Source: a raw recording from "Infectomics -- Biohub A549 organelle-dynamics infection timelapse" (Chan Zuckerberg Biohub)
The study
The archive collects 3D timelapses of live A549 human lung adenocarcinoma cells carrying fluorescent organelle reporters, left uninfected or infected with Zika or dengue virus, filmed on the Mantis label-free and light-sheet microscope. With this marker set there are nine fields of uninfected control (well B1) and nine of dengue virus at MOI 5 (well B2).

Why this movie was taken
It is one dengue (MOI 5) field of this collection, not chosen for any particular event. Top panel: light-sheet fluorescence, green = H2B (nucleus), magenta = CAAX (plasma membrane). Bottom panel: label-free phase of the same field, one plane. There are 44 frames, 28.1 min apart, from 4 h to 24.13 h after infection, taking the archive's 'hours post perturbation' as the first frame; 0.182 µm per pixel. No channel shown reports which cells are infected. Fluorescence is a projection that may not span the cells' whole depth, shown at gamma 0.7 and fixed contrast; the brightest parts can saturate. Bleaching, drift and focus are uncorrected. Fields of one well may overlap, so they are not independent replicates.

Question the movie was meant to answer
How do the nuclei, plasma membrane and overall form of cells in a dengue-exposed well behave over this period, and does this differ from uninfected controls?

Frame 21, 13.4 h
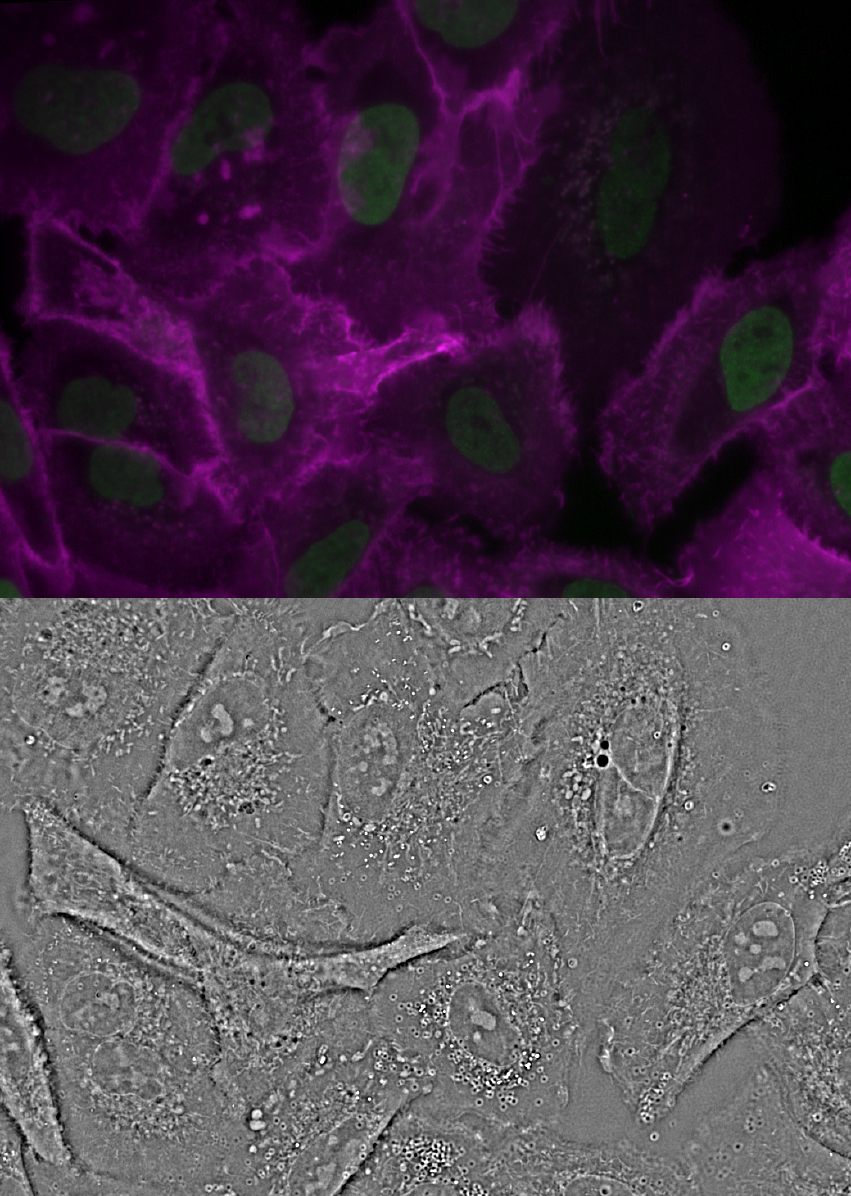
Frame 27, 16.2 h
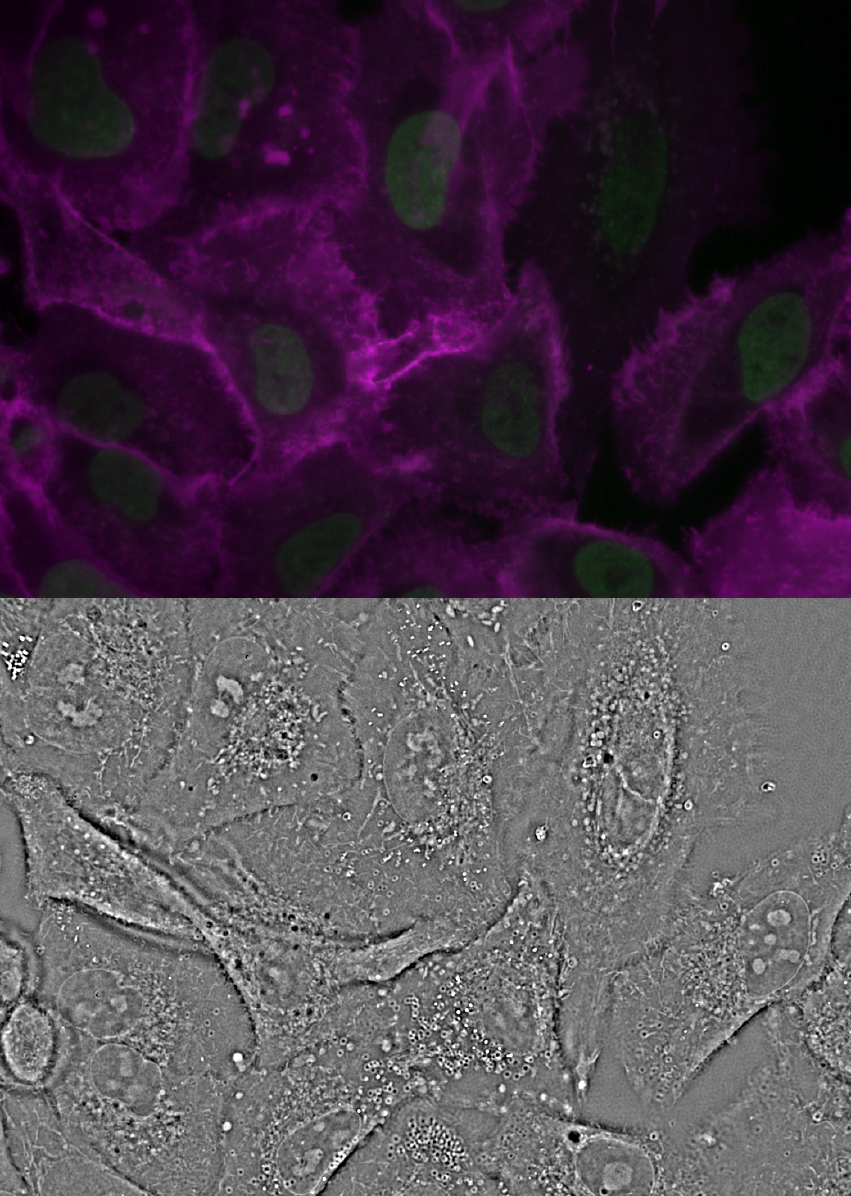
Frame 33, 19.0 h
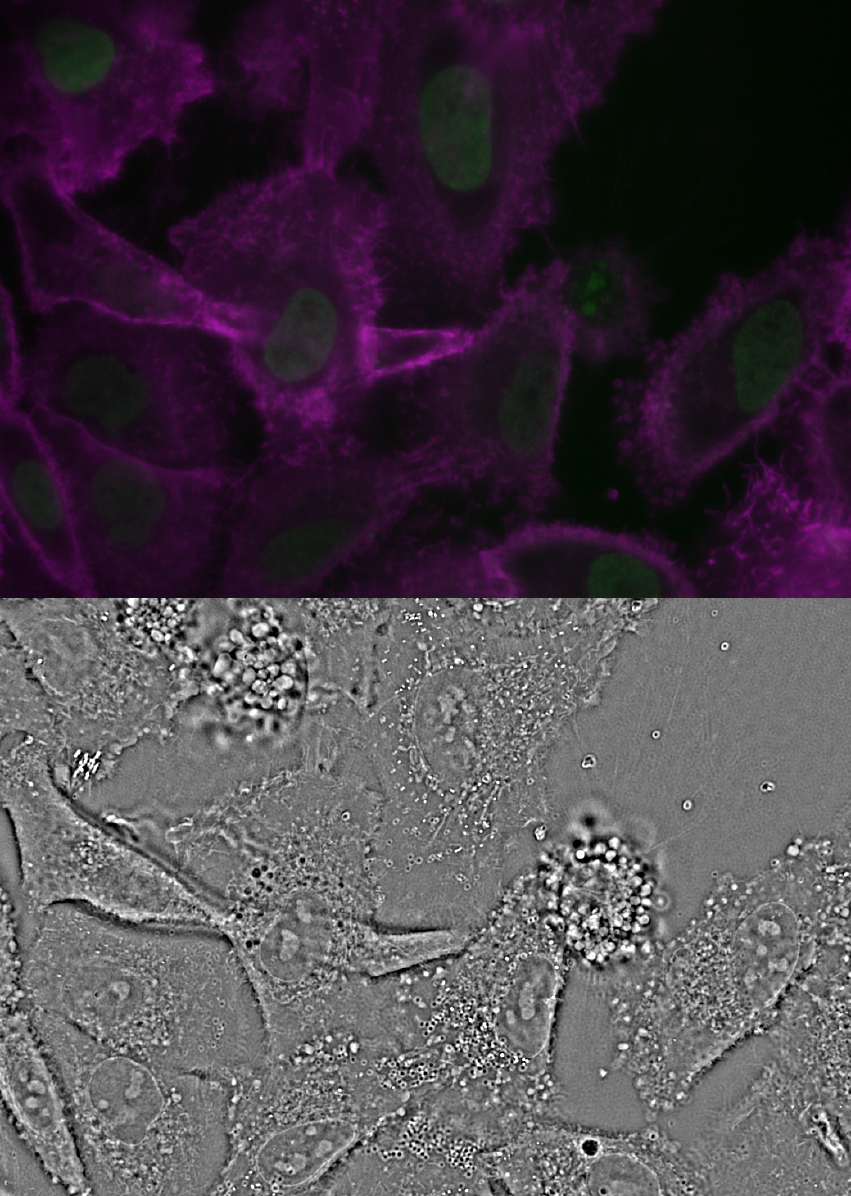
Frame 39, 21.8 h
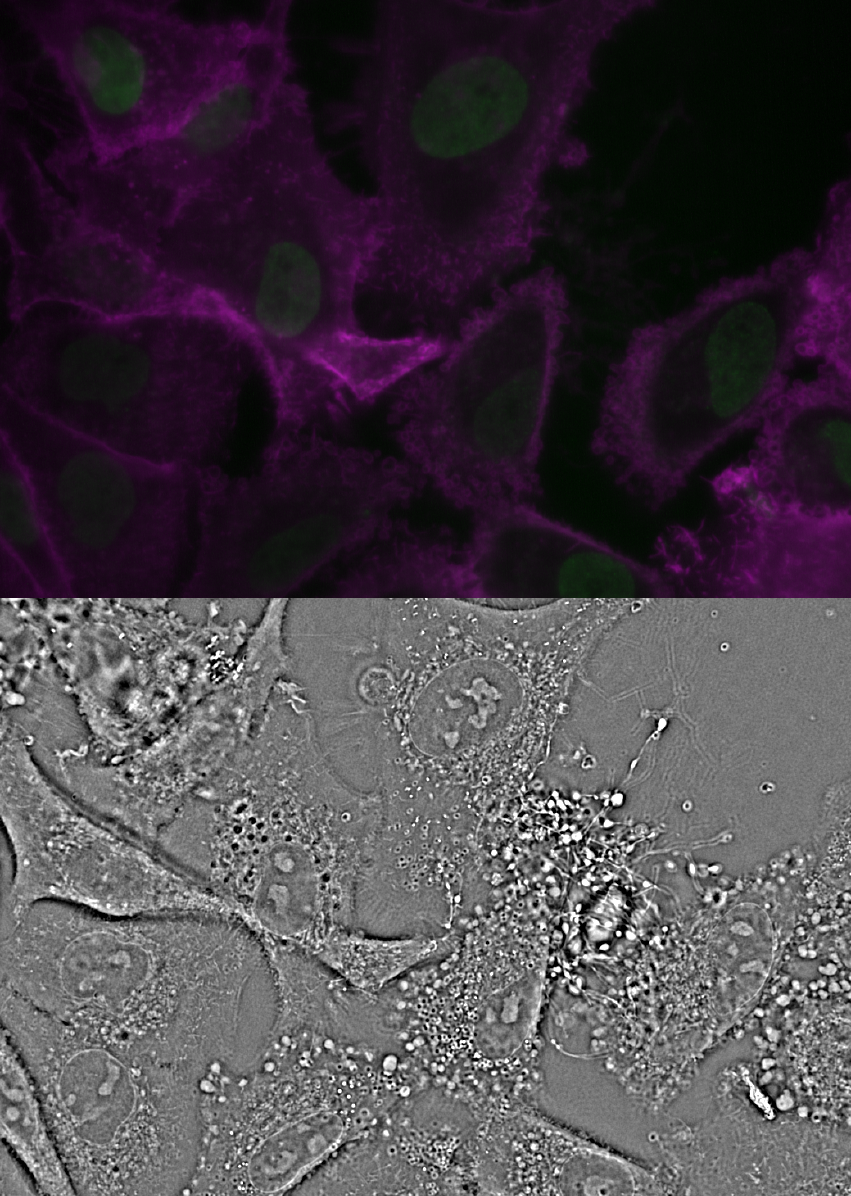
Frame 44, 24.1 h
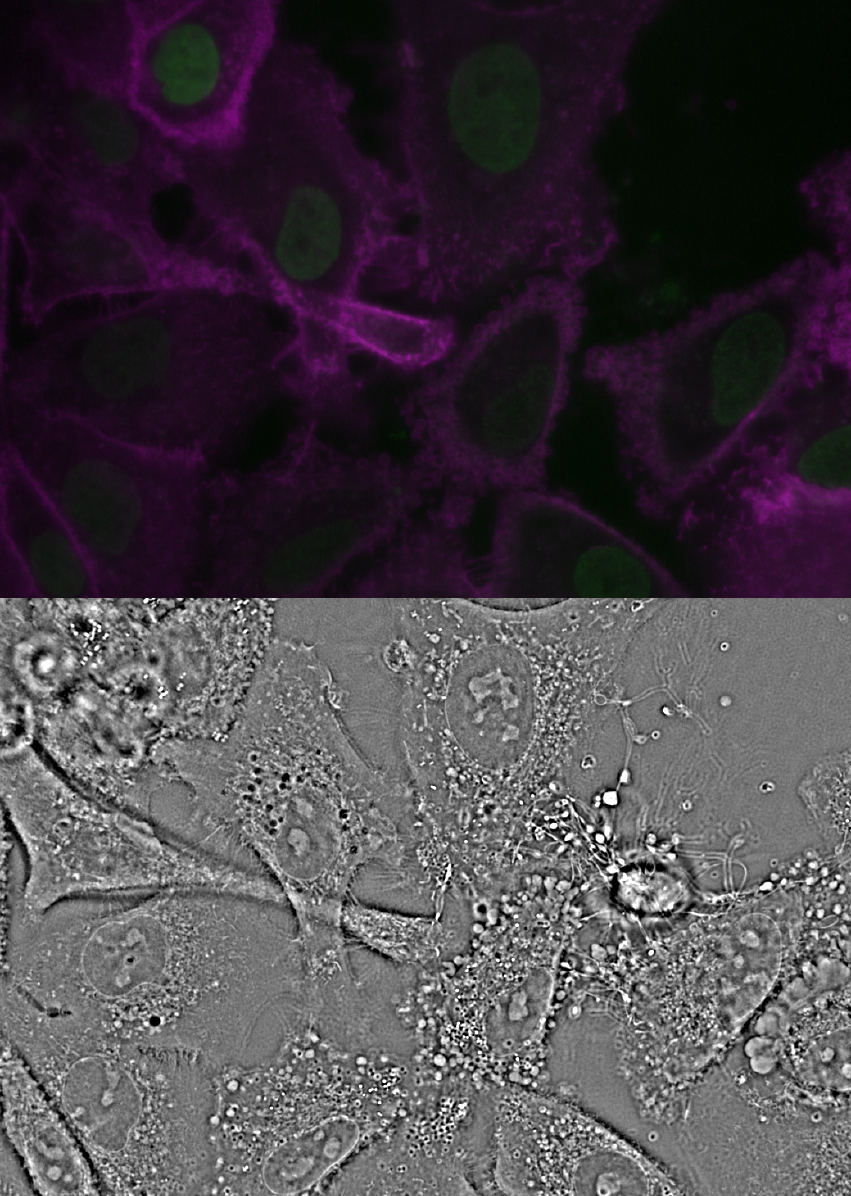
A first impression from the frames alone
Three cells detach and bleb within about an hour, one of them separated from the other two by a surviving cell. Seen: all three are flat at 18.0 h. Two are blebbing masses at 18.5 h and the third by 19.0 h, with H2B fragments in two. The central cell between them keeps an intact nucleus. Established: dengue can kill A549 cells by apoptosis. Inference: the cells may have shared infection timing at MOI 5, a diffusible death signal or a local insult. Contact spread alone fits poorly, because the cell in between survives. Three events could still cluster by chance.

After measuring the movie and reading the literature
Dengue-well cells start dying around the same time
Three cells in one dengue-treated field round up and bleb within about an hour near 18.5 h; 11 of the 17 such deaths scored in four fields of that well fall within the same 2.8-hour stretch and no clear ones were seen in two untreated fields, so a well-wide start of cell death explains the trio about as well as any local link, although the cause was not tested.

What could not be tested comes first. No channel reports infection or caspase activity, there is no vehicle control, and each condition is one well. The virus as cause, and apoptosis as the kind of death, are inferred.

The first reader's description is right for 3 of 3 cells. They are flat at 18.0 h; two are blebbing masses by 18.5 h and the third by 19.0 h. Their nuclei disappear from the H2B channel, with fragments in two. The cell between the binucleate cell and the others keeps an intact nucleus to 24.1 h. Two refinements matter. The two left-hand cells touched, so only the binucleate cell is separated. And the central survivor is not special: of about 13 nuclei visible before the event, three are lost.

Does the trio need a local cause? In four of the well's nine fields I scored 17 blebbing deaths by eye. Eleven of 17 begin in frames 28-33 (16.7-19.0 h), one before and five after. Two of nine uninfected fields show dividing cells and no clear blebbing corpses, though a few small rounded cells there were not checked at full resolution. The concentration in time exceeds a uniform rate after the first death (P about 0.008, assuming independent deaths).

Pooled over four fields, nothing local is detected: same-field deaths are no closer in time than deaths in different fields (P = 0.73), nor are nearer pairs closer in time (P = 0.62), and some field shows so tight a triplet in 67% of shuffles. Three results point the other way. Three of the five close pairs come from the main field's three pairs, against 2 of 27 elsewhere. A prespecified trio would be this tight in only 2-4% of draws. And automatic texture measures rose in controls as well, so the contrast between wells rests on scoring by eye.

The best reading is a well-wide onset of virus-associated death, at about 65%. Local coupling, perhaps between the touching pair, and inoculum toxicity remain open. Image shifts common to both wells, and corpses that last for hours, argue against an imaging cause; projection could only hide fragments.

The record reports no such analysis. The nearest paper opened follows dengue infection in single living U2OS cells, and the passages read do not treat death (PMC9640912); another times Zika damage in A549 in bulk (PMC9431523). What is left as new is a small set of death times: a real but ordinary cytopathic effect.

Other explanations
1. Local contact or diffusible death signal (about 15%). For: all three main-field pairs are within one frame; UL1 and UL2 touch and die one frame apart; o2 has two deaths at frame 29. Against: no excess over four fields and no distance-time relation; the binucleate cell dies about 100 um from UL1 in the same interval.
2. Well-wide insult unrelated to virus replication, such as inoculum or vehicle toxicity or a medium or temperature event (about 13%). For: untreated wells received no vehicle; timing is shared across fields. Against: no scored death before frame 21 (13.4 h) apart from a corpse already present at frame 1 in o4; instrument shifts occur in both wells.
3. Shared lineage or cell state of UL1 and UL2 (about 5%). They lie side by side from frame 1, but sisterhood was not seen and it cannot explain the binucleate cell.
4. Imaging, splice or local light damage artefact (about 2%). Corpses persist and nuclei are lost; control fields, presumed lit the same, show no clear deaths.

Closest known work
Nearest opened: PMC9640912 (passages), live imaging of dengue-infected U2OS cells at MOI 10, every 20 min over 20 h; reporter signal from about 8 h, half-maximum at about 14 h on average. Same: single-cell dengue time course over about the same hours. Differs: other cell line; the passages read concern infection and ER, not death or its clustering.
PMC9431523 (opened, passages): impedance of Zika-infected A549; damage is 19.4 h later per tenfold lower MOI. Same: dose-timed flavivirus damage in A549. Differs: Zika, bulk signal. It cites a dengue impedance study (Cheng 2015), not opened.
PMC2045667 (not opened; abstract opening): dengue elicits the unfolded protein response in A549, proposed to drive apoptosis.
PMC5618009, PMC8024479 (not opened; abstracts): reviews of flavivirus control of apoptosis.
PMC7150866 (not opened; abstract): interferon-dependent bystander apoptosis with La Crosse virus in keratinocytes; closest to rival 1.
PMC6303304 (not opened): sister-cell correlations under drug; relevant to rival 3.
Left as new: only the per-cell death times for this A549 dengue well, a new case of a known cytopathic effect.

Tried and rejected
Automatic corpse detection: fine local variance ended at 30.2, 30.1, 24.7 and 21.6% in dengue fields and 29.3 and 26.1% in controls; coarse band-pass energy also rose in controls. Neither is death-specific (granular, rounded and crowded cells appear to score), so deaths were scored by eye, unblinded, from sampled frames outside the main burst. 
Ambiguous control cells: a knobbly rounded cell at the right edge of one control (frame 34) and small rounded or knobbly cells in the other (frames 41-44) were read as dividing or recently divided, not checked at full resolution; so the control count is zero clear deaths, not proven zero. 
Edge deaths (o5 frame 30, one of o2 frame 29, o4 frame 44) may be first-seen times; without them 9 of 14 fall in frames 28-33, and P was not recomputed. 
A corpse in o4 at frame 1 was excluded, as was a bulging right-edge cell in the main movie that keeps its nucleus at frame 44. 
Field overlap: edge patches at frame 30 matched at 0.22 or less, with no positive control. Phase-correlation shifts are often pinned to zero and only show shared larger shifts.

